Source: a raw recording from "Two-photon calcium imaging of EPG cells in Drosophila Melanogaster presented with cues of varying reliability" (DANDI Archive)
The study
The authors image EPG (head-direction, or compass) neurons in head-fixed Drosophila walking on an air-supported ball, with a visual stripe and/or wind as direction cues. They ask how cue reliability shapes the head-direction signal and how cues are combined and learned.

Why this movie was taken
It is one of many recordings, here from a block before stripe and wind were paired. Adult female, fly 40, 60D05/GCaMP7f; the bright stripe is the only cue and moves with the fly's turns. GCaMP7f brightens with calcium. The protocerebral bridge, where each half maps the full circle of directions, runs across the frame. Top: fluorescence, mean of 12 planes. Bottom: rise above each pixel's 20th percentile in the clip; leftover brain movement also shows there. 183 frames, about 0.33 s apart, 0 to 59.48 s; three volumes averaged per frame, so fast changes are blurred and depth is lost. Rigid motion correction, smoothing, fixed contrast; possibly mirrored; scale not recorded. Cumulative heading (degrees, sampled every 1.5 s): -1 to 14 until 7.5 s, 63 at 9 s, 76 at 12 s, 40 at 18 s, 61 at 21 s, 153 at 22.5 s, 154 at 24 s, 87 at 27 s, 49 at 31.5 s, then 24 to 61. The excerpt had the most turning of three random stretches.

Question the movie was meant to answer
Where along the bridge is EPG activity, does it change over time, and how, if at all, does it relate to the fly's heading?

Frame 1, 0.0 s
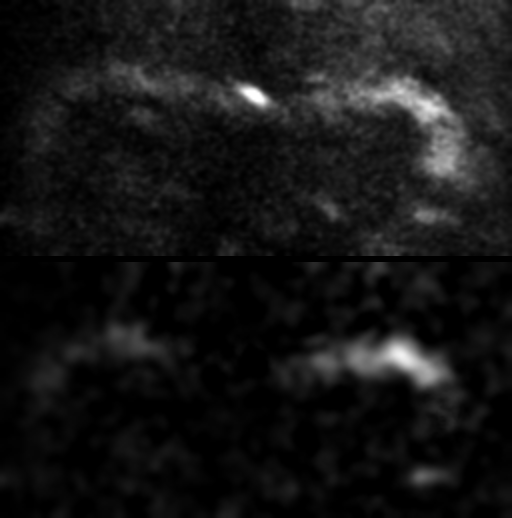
The EPG neurons are the fly's compass cells. From other work, each takes input in one wedge of the ellipsoid body ring and sends an axon to one glomerulus of the protocerebral bridge, so the circle of headings is laid out once in each half. Recurrent excitation and broad inhibition, including from Delta7 neurons in the bridge, confine activity to a single bump on the ring, seen here as one bump per half. Turning signals carried by PEN neurons push the bump around, while visual ring neurons tie it to landmarks. With the stripe as the only cue, the test is whether the bump shifts as the fly turns.

At the start, with heading near zero, the EPG population already holds a bump: GCaMP7f calcium peaks around the shoulder of the brighter half, with a shoulder of activity extending toward the midline, and a weaker peak sits partway along the other half, probably its partner. The imbalance may reflect expression or imaging depth rather than firing. The intense spot near the midline and much of the bright outer descending arm nearly vanish once baseline is removed, so neither marks the current bump. One frame cannot show which heading this position encodes.

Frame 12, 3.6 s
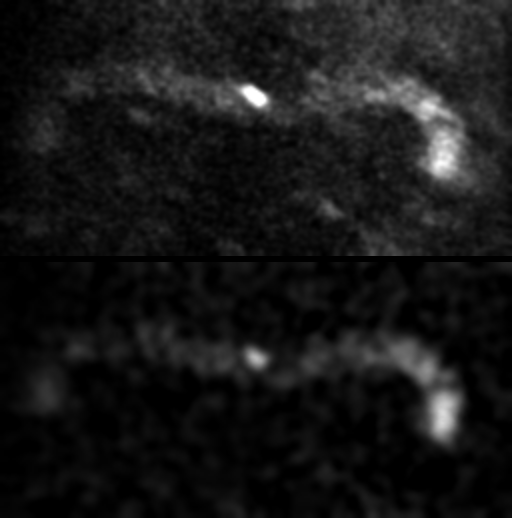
The EPG bump loses its compact form: activity spreads along much of the bridge before the outer descending arm of the brighter half briefly takes the lead. Calcium first spreads from the shoulder toward the midline, then recruits the arm by about 2 s. It falls back to the shoulder by 2.9 s, and by 3.6 s the arm holds the peak while the shoulder is dimmer. The outer arm's EPG axons are therefore responsive despite their high baseline.

In the weaker half, the peak gives way to diffuse activity reaching toward the midline, with some at that half's far end, and the midline spot rises above baseline. Both halves are so broadly active between about 1.3 and 3.3 s that the position on the ring is poorly defined. The move from shoulder to arm could therefore be an outward shift, or a re-formation approached from the other side, because opposite ends of each map are neighbours on the ring.

Heading rises only from 0 to 14 degrees by 3 s, so a shift this large seems out of proportion to turning. A weak, broad bump may be loosely anchored, but brain movement in depth could also change which glomeruli look bright.

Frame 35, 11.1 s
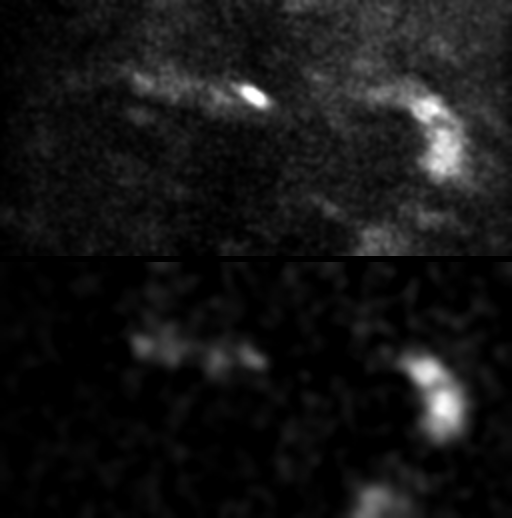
The compass bump weakens, re-forms on the inner glomeruli, then jumps to nearly the opposite side of the ring as the fly turns. From about 5 to 7 s EPG calcium is low. As heading slips from 13 degrees at 4.5 s to -1 at 6 s, activity shifts from the outer arm to the stretch between midline and shoulder in the brighter half, with fainter activity in the other half's outer arm. Since opposite ends of each map are neighbours on the ring, this would be outward movement across the seam.

Between 7.5 and 9 s heading rises from 2 to 63 degrees. The inner glomeruli go quiet by 8.2 s while, in the brighter half, the arm strengthens first, at 7.5 to 7.8 s, and the slope between shoulder and arm leads by 8.5 s. The weaker half drops its outer activity for a patch partway along. This order suggests inward travel across the seam, with PEN input and stripe motion probably driving it, rather than an outward sweep past the shoulder. The jump is close to half a turn of the ring and takes only three or four frames, so its direction is not certain.

By 9.8 s the peak slips about one glomerulus outward and then largely holds while heading changes little. Its greater strength may reflect movement, since EPG bump amplitude varies with turning speed in other work (PMC5440168), though signal rising below the bridge means a depth shift could contribute.

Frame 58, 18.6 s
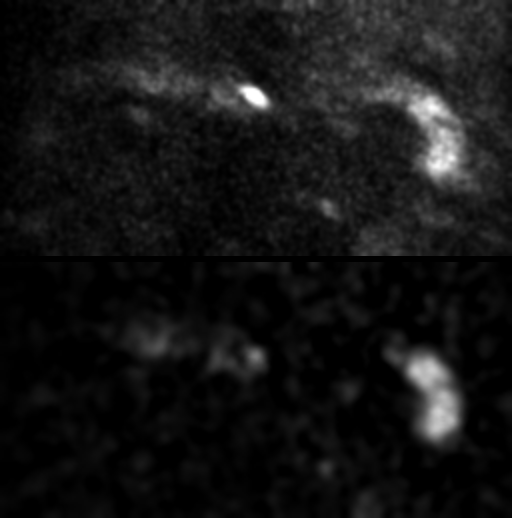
The EPG compass keeps a strong bump in the same outer stretch of the bridge, then swings outward and back. In the brighter half, calcium favours the shoulder at 12.4 s, evens out and weakens by 13.7 s, then peaks at the shoulder again at 15 to 16 s. By 17.3 s the shoulder is dim and the end of the outer arm leads; at 18.6 s both are active. As the peak moves outward, the weaker half's activity shifts from its outer part to beside the midline, the same direction across the bridge, as paired copies would.

Heading falls gradually from 76 degrees at 12 s to 50 at 16.5 s with little net shift, so the bump does not follow this part of the return closely. It then falls to 40 at 18 s, with the outward swing, and turns back to 49 by 19.5 s, as the bump returns inward from 18.3 s. Falling heading thus goes with outward movement, the sign expected if the jump at 7.5 s went inward across the seam. The swing, about two glomeruli or 90 degrees, is much larger than the 10-degree turn sampled, so drift or an unsampled brief turn may add to it.

Brain movement contributes little to the swing: the tissue shift near 17 s is momentary, whereas the paired displacement lasts about a second. The midline spot also brightens as the bump's partner reaches it, so that brightening may be partly EPG activity.

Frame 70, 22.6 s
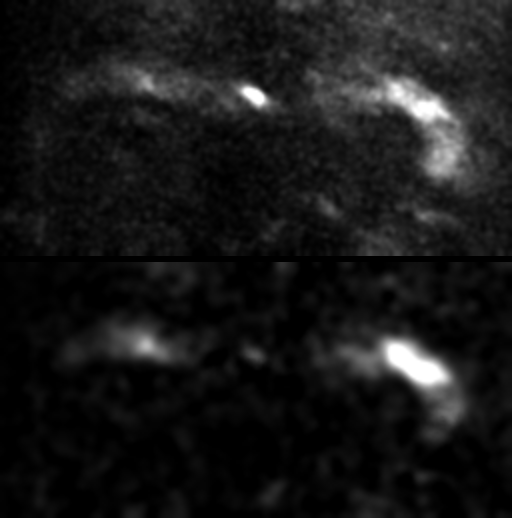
The EPG bump stays strung along the shoulder and outer arm of the brighter half until about 21.9 s, with the lead passing back and forth between them, then strengthens sharply and shifts inward. By 22.6 s calcium is intense at the shoulder, a fainter tail reaches toward the midline, and the outer arm is dim. The weaker half brightens too, partway along and toward its outer end, having lost its earlier activity beside the midline. Both maps thus lean the same way across the bridge, as paired copies would.

The surge begins within or just after a fast turn, from 61 degrees at 21 s to 153 at 22.5 s, and probably reflects stronger turning-related drive. The direction agrees with the outward swing as heading fell to 40 degrees at 18 s: rising heading moves the bump inward, falling heading outward. By 22.6 s the bump has shifted only about one glomerulus, roughly 50 degrees, against a 92-degree turn. It therefore seems to lag, through circuit delay, calcium kinetics and frame averaging. Brain movement could explain some of the earlier wavering, when signal below the bridge came and went.

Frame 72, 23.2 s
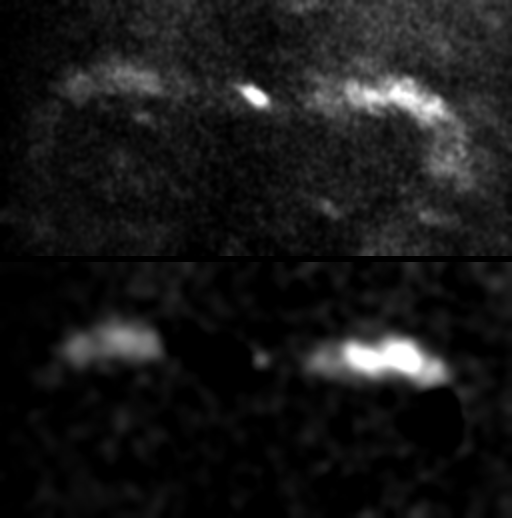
The EPG bump keeps travelling along the bridge, with one edge recruited as the other goes quiet. In the brighter half, calcium spreads inward from the shoulder by 22.9 s. By 23.2 s the next glomeruli toward the midline nearly match the shoulder, while the outer arm has fallen to its baseline or below. In the weaker half, activity leaves the inner side and strengthens toward the outer end. Both maps shift the same way across the bridge, as paired copies should, and the nearly steady midline spot makes brain movement a weaker explanation here.

Heading reads 153 degrees at 22.5 s and 154 at 24 s, so most of this shift follows the large turn. The bump is probably catching up, with calcium kinetics and frame averaging adding delay, although an unsampled turn could intervene. Since 21.9 s it has moved inward by about 110 degrees of the ring, two to three glomeruli, close to the 92 degrees the fly turned. Broad inhibition probably helps silence the trailing edge. This smooth, paired shift makes a real inward movement with rising heading more likely than a momentary fluctuation.

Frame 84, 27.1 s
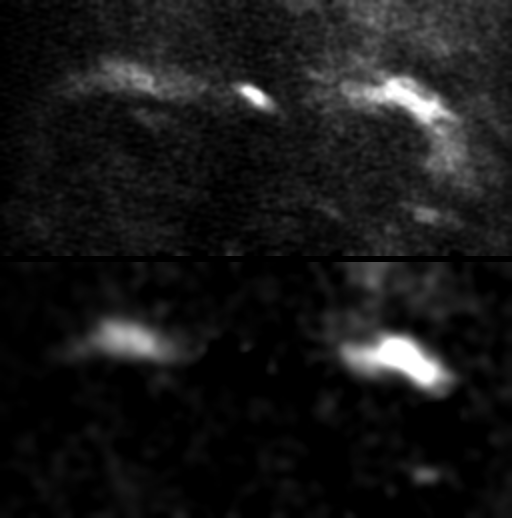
The EPG bump first holds its inner position, then moves back outward by a little under one glomerulus as the fly turns back. Until 24.5 s, calcium stays strongest at the brighter half's shoulder and just inside it, fitting the unchanged heading near 154 degrees. By 25.2 s the inner glomeruli dim and the slope beyond the shoulder is recruited, while the weaker half loses its outer patch. Both halves swing back inward at 26.5 s, then outward again by 27.1 s, when the weaker half spreads toward the midline.

Heading falls to 137 degrees by 25.5 s and 87 by 27 s, so the net shift has the sign already seen, outward for falling heading, as PEN drive and stripe motion would predict. Its size falls short: about 30 degrees of the ring against a 67-degree turn, so the bump again lags or is loosely tied. The 26.5 s reversal could be a brief unsampled turn or brain movement; at 27.1 s, signal above and below the bridge makes the latter plausible.

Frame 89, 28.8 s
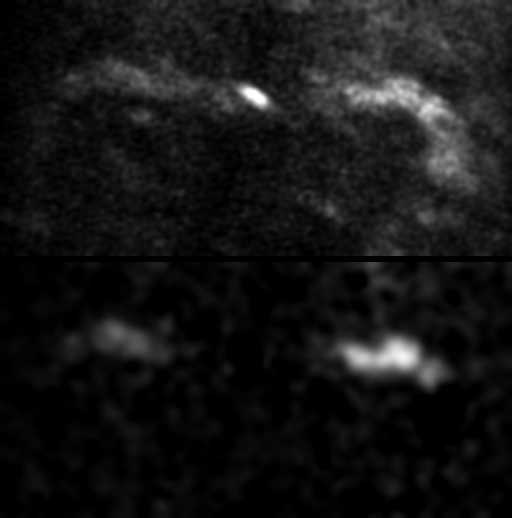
The EPG bump loses strength and leans slightly back inward. In the brighter half, calcium at the shoulder and the slope beyond it declines from about 27.8 s. The slope fades most, while the glomeruli just inside the shoulder stay active, so by 28.8 s their balance with the shoulder has moved inward by roughly half a glomerulus. The weaker half dims too, with at most a slight outward lean, so the paired shift is small.

The fading takes about a second, probably longer than GCaMP7f decay alone, so EPG firing is likely easing off, perhaps because turning or walking drive has dropped. Recurrent excitation would keep the remaining bump alive. Signal above and below the bridge also fades, so a return from a depth shift may contribute, although the midline spot is steady.

Heading rises briefly from 87 degrees at 27 s to 99 at 28.5 s before falling again. The small inward rebalancing therefore has the sign expected for rising heading.

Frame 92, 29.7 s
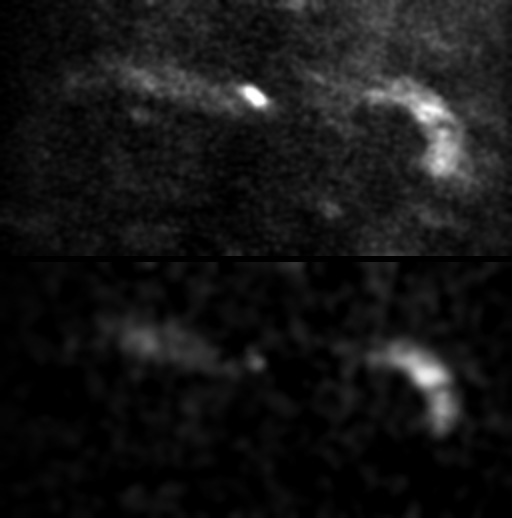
The EPG bump now travels smoothly outward, each stretch of the bridge being recruited as the one behind it quiets. In the brighter half, calcium starts at the shoulder and just inside it. The slope beyond brightens by 29.1 s and leads by 29.4 s, and by 29.7 s activity reaches well down the outer arm while the inner glomeruli go nearly silent. The weaker half loses its outer signal and spreads faintly toward the midline, so both maps shift the same way. PEN drive at the leading edge and broad inhibition behind it would produce this.

Heading falls from 99 degrees at 28.5 s to 65 at 30 s, so this strengthens the rule that falling heading moves the bump outward. The shift is nearly two glomeruli, about 80 degrees of the ring, against a 34-degree turn. The bump now overshoots; part of this may be catching up with the larger fall since 24 s. Slight brain movement may contribute, since the midline spot flickers, but it would not easily explain such ordered, paired recruitment.

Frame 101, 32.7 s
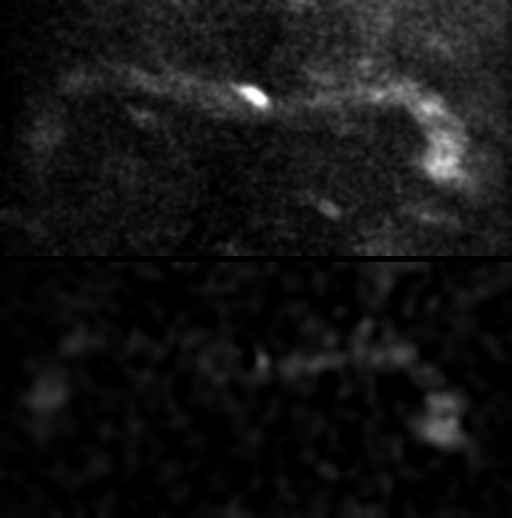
The EPG bump finishes its outward run, narrows onto the end of the outer arm, then weakens. In the brighter half, the lead passes from the slope to the arm by 30.1 s, and by 31.4 s calcium is compact at the arm's end with the shoulder nearly silent. The weaker half's activity slides toward the midline in step, supporting a real paired shift. Heading falls to 49 degrees by 31.5 s, again matching falling heading with outward movement, though the bump seems to travel further than the net turn.

From 31.7 s the peak fades, probably as turning or walking drive eases. By 32.7 s faint activity lies between midline and shoulder in the brighter half and at the far outer end of the weaker half. Because each half maps a full circle, a bump leaving one end should re-enter at the other, so this may be wrap-around beginning. However, the signal is weak, the arm is still active, and the midline spot's paired dark and bright edges indicate slight brain movement.

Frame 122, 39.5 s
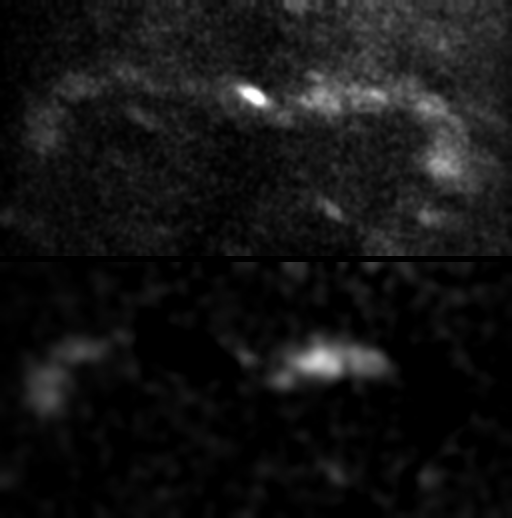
The EPG bump wraps around the compass, leaving the outer end of each map and re-entering at its other end. It first does so weakly: at 33.3 to 34.3 s faint activity lies between midline and shoulder in the brighter half and at the weaker half's far outer end. By 35.0 s this is gone, and by 35.9 s the brighter half's arm end is strongly active, with its partner beside the midline. The stronger passage follows. At 37.3 s the arm end fades as glomeruli near the midline awaken, and the weaker half lights its far outer end. By 38.6 s a strong bump sits between midline and shoulder; by 39.5 s it spreads toward the shoulder while the arm is silenced, and the weaker half's bump also extends inward.

This paired, ordered handover fits one ring bump, with broad inhibition suppressing its former site; brain movement explains it poorly. Direction follows heading at each step: heading rises from 48 to 61 degrees by 34.5 s as the bump backs onto the arm, then falls to 45 at 36 s, 36 at 37.5 s and 24 at 39 s as it wraps outward. Size does not match: from 35 s the bump covers about 170 degrees of the ring for a 37-degree turn, so a high gain, drift or loose stripe anchoring must add to the turning signal.

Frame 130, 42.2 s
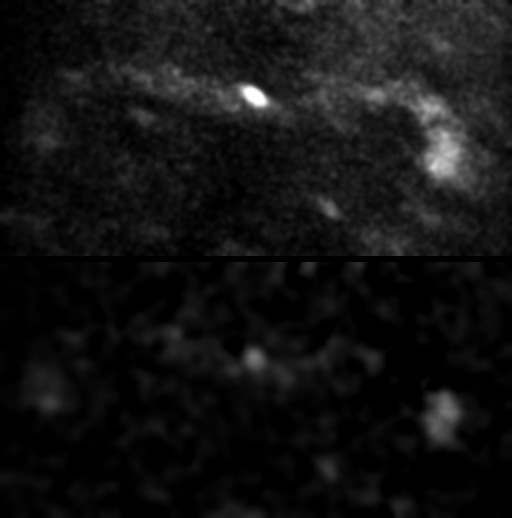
The EPG bump backs up and wraps around the compass the opposite way, returning to the outer arm it left at 37.3 s. After 39.9 s, calcium in the brighter half withdraws from the shoulder side and extends toward the midline, while the weaker half's bump contracts onto its far outer end. The inner glomeruli still lead at 41.2 s, then fade quickly. By 41.8 s weak activity is split between them and the arm's end, and by 42.2 s the arm dominates, with the weaker half's outer end fading and faint signal spreading near the midline.

Adjacent wedges on the ring occupy opposite ends of each map, so this can be a short step, with inhibition silencing the losing site. The midline spot also brightens, partly perhaps because the bump now passes next to it; slight brain movement may contribute, but hardly explains the paired exchange.

Heading rises from 24 degrees at 39 s to 33 at 40.5 s and 46 at 42 s. Inward movement with rising heading is the expected sign, so turning signals, helped by the stripe, probably pull the bump back. It moves about 75 degrees of the ring for a 22-degree turn, again further than the fly.

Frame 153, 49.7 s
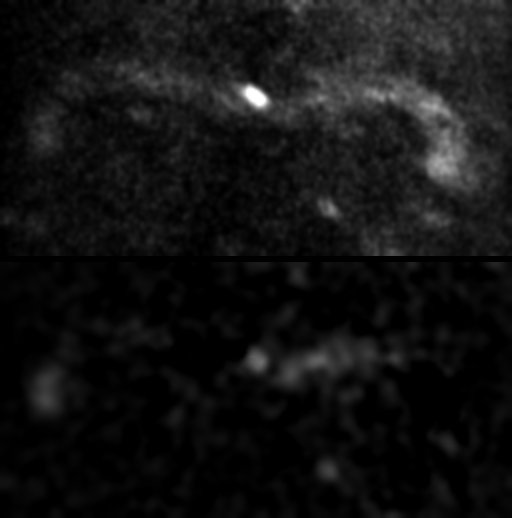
The EPG bump settles back into the outer arm, then wraps around the compass again in the outward direction. After a weak, diffuse state at 43.5 s, calcium in the brighter half returns to the slope and arm by 44.8 s, while its partner lies on the midline side of the weaker half. The slope then quiets as the arm's end intensifies to a peak at 47.1 s, when activity beside the midline spills into the brighter half's innermost glomeruli and the weaker half's outer end awakens. By 48.4 s old and new sites share the signal, and by 49.7 s the arm is silent, probably through broad inhibition.

This repeats the order of the 35.9 to 39.5 s passage, which favours a genuine ring structure over brain movement, though the midline spot's flicker shows some movement.

Heading rises from 46 degrees at 42 s to 60 at 45 s as the bump settles inward on the slope and arm. It then falls to 50 at 46.5 s and 24 at 48 s as the bump wraps outward. As in the earlier passage, a low heading near 24 degrees goes with activity on the inner glomeruli, so similar headings bring back similar places. The excursion, about 160 degrees of the ring for a 36-degree turn, is still too large for one-to-one tracking, and it continues after 48 s as heading recovers slightly to 30.

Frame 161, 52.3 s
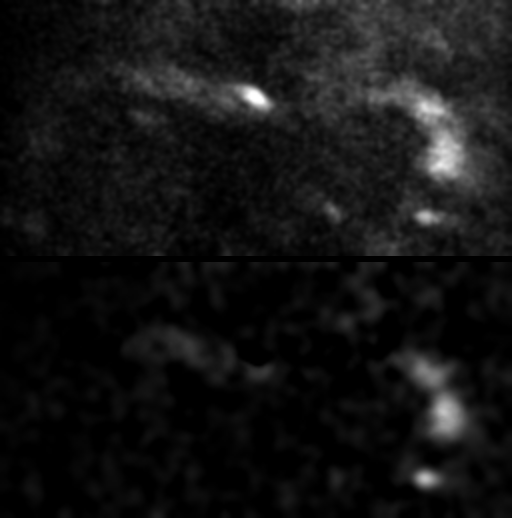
The EPG bump returns to the outer arm, the second reversal of an outward wrap, but this time it looks more like fading and re-forming than smooth travel. In the brighter half, calcium between midline and shoulder weakens by 50.7 s without first withdrawing toward the midline. The arm's end then lights at 51.0 s and strengthens to 52.0 s, as the weaker half's outer end goes quiet and faint activity appears beside the midline. Because the two sites are near neighbours on the ring, a weakened bump could be captured by the adjacent wedges, with inhibition silencing the old site.

By 52.3 s the bump broadens inward onto the slope, and its partner spreads away from the midline in the same direction. The new spot below the arm and the midline spot's dark upper edge suggest brain movement at that moment, so this last step is less secure.

Heading rises from 30 degrees at 49.5 s to 53 at 51 s and is nearing 60 at 52.5 s, so both the switch and the later spread onto the slope have the sign expected for rising heading. Turning signals probably bias where the weakened bump re-forms, with the stripe helping to place it.

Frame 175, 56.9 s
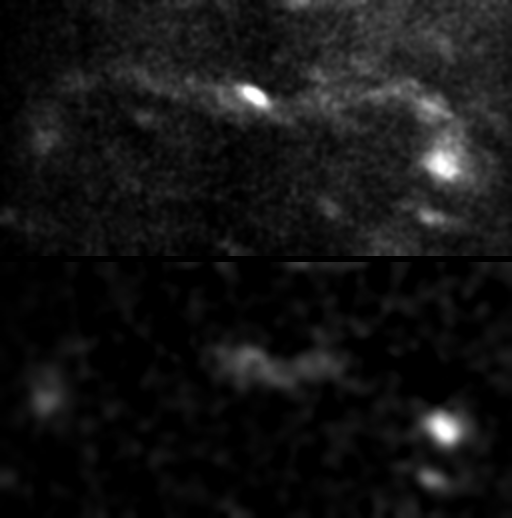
The EPG bump hovers at the seam of the compass map, pushing outward, slipping back and pushing outward again. In the brighter half, the slope goes quiet by 53.3 s, leaving calcium at the arm's end while faint signal crosses the midline into the innermost glomeruli. At 55.2 to 55.6 s the slope is active again and the partner spreads back along the weaker half. By 56.2 s the arm's end is intense, the innermost glomeruli are active and the weaker half's far outer end lights up. At 56.9 s the arm's end is more compact and this pattern persists.

Because opposite ends of each map represent neighbouring headings, one bump straddling the seam can light both ends at once. The pattern resembles 47.1 s, just before the last wrap, but no handover has followed yet.

The rocking keeps time with the fly's small turns. Heading goes from 60 degrees at 52.5 s to 42 at 54 s, back to 58 at 55.5 s and to 42 again at 57 s, and the bump moves outward, inward and outward in step. Each swing covers about 100 degrees of the ring, or two glomeruli, for a turn of only 16 to 18 degrees. The spot below the arm brightens further to about 53 to 54 s, fades by about half by 55 s and partly recovers near 56.5 s, on a different schedule from the bump; a depth shift or another neurite is possible.

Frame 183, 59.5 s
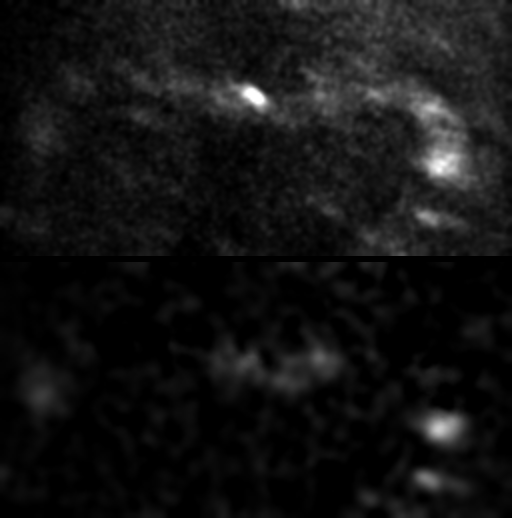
The EPG bump stays at the seam of the compass map, its weight easing toward the innermost glomeruli without completing another wrap. In the brighter half, calcium at the arm's end stays intense until 57.2 s and then dims by 57.8 s. It reaches slightly back toward the slope through 58.5 s and is compact again by 59.2 s. Faint activity on both sides of the midline persists and grows a little in the brighter half's innermost glomeruli, while the weaker half's far outer end fades by 59.5 s.

The bump is probably held between neighbouring wedges: recurrent excitation sustains it, but neither site gains enough drive to silence the other. Easing walking or turning drive could explain the dimmer arm. Brain movement may add to the small midline changes, since a dark gap opens beside the midline spot.

Heading reads 42 degrees at 57 s and 41 at 58.5 s, so a nearly stationary bump fits here: when the fly stops turning, the bump stops too. The seam was also the bump's place when heading passed through the mid-40s near 36 and 42 s, which suggests that bump position follows heading, though with excursions larger than the turns.

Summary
EPG neurons hold the fly's heading as one calcium bump on the ellipsoid body ring, copied into each half of the bridge. From other work, recurrent excitation sustains it, broad inhibition keeps it single, PEN input moves it (PMC5440168) and visual input anchors it. Here the bump starts at the brighter half's shoulder, loses its compact form by 3 s, and re-forms weakly on the inner glomeruli at 5 to 7 s. As the fly turns at 7.5 to 9 s it jumps to the slope and outer arm, probably inward across the map's seam. It swings briefly outward at 17 to 18 s. During and just after the fast turn around 22 s it brightens strongly and shifts inward, then returns outward from 25 to 31.4 s as the fly turns back. It crosses the seam weakly at 33 to 34 s and strongly at 36 to 39.5 s, returns by 42.2 s, crosses again at 47 to 49.7 s and re-forms in the outer arm by 52 s. It then rocks at the seam and ends straddling it. The other half's fainter activity moves in step throughout, except when the bump is weak, as paired copies should.

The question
EPG activity forms a localised bump in each half, and it moves. It peaks at the shoulder at 0.0 and 22.6 s, spans shoulder and outer arm at 29.7 s, lies between midline and shoulder at 39.5 s and straddles the seam at 59.5 s. It does relate to heading: rising heading goes with inward movement in the brighter half, falling heading with outward movement. Of 26 sampled heading changes of at least 8 degrees, 22 fit this sign, including all 12 after 31.5 s; with the recordings shifted against each other, about half fit. The wraps follow the sampled falls to 24 degrees at 39 and 48 s, and the returns follow the rises.

The match in size is poor. The large turn at 22 s moves the bump about as far as the fly, but small turns between 24 and 61 degrees move it several times further; one overall slope is near two. Such a slope would nearly bring the bump round to the same shoulder at 0 and 153 degrees. The first 7.5 s fit worst, when the bump is weak. Heading sampled every 1.5 s, lost depth and brain movement limit how far gain can be separated from drift. Drift is possible in principle: in another fly under the stripe, activity slid along much of the bridge while heading hardly changed.

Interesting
First, bump strength varies: it is low at 5 to 7 s, 34 s and 43.5 s and highest from about 22.6 to 28 s. Turning or walking drive may set EPG gain, as bump amplitude varies with turning speed in other work (PMC5440168). Yet the bump stays bright from 22.5 to 24 s while heading is unchanged, and across the clip strength does not clearly follow sampled turning. I am sure of the changes, not of the cause. Regressing amplitude on full-rate ball speed, with a calcium-insensitive fluorophore to correct for depth, would test this.

Second, small turns produce large bump movements near the seam, sometimes by ordered handover (36 to 39.5 s), sometimes by fading and re-forming (50.7 to 52 s). A high or uneven gain, or weak anchoring that lets the bump hop between favoured positions, could explain this. I am fairly confident of the direction, moderately of the size. Ring imaging with full-rate heading and stripe position, in stripe and darkness, would separate gain from drift.

Third, the spot below the outer arm comes and goes: above baseline at 0.0 s, nearly absent at 29.7 s, brightest near 53 s and still bright at 59.5 s. It could be an active neurite or a depth shift; confidence is low. Unprojected planes, a structural label and tracing would decide.

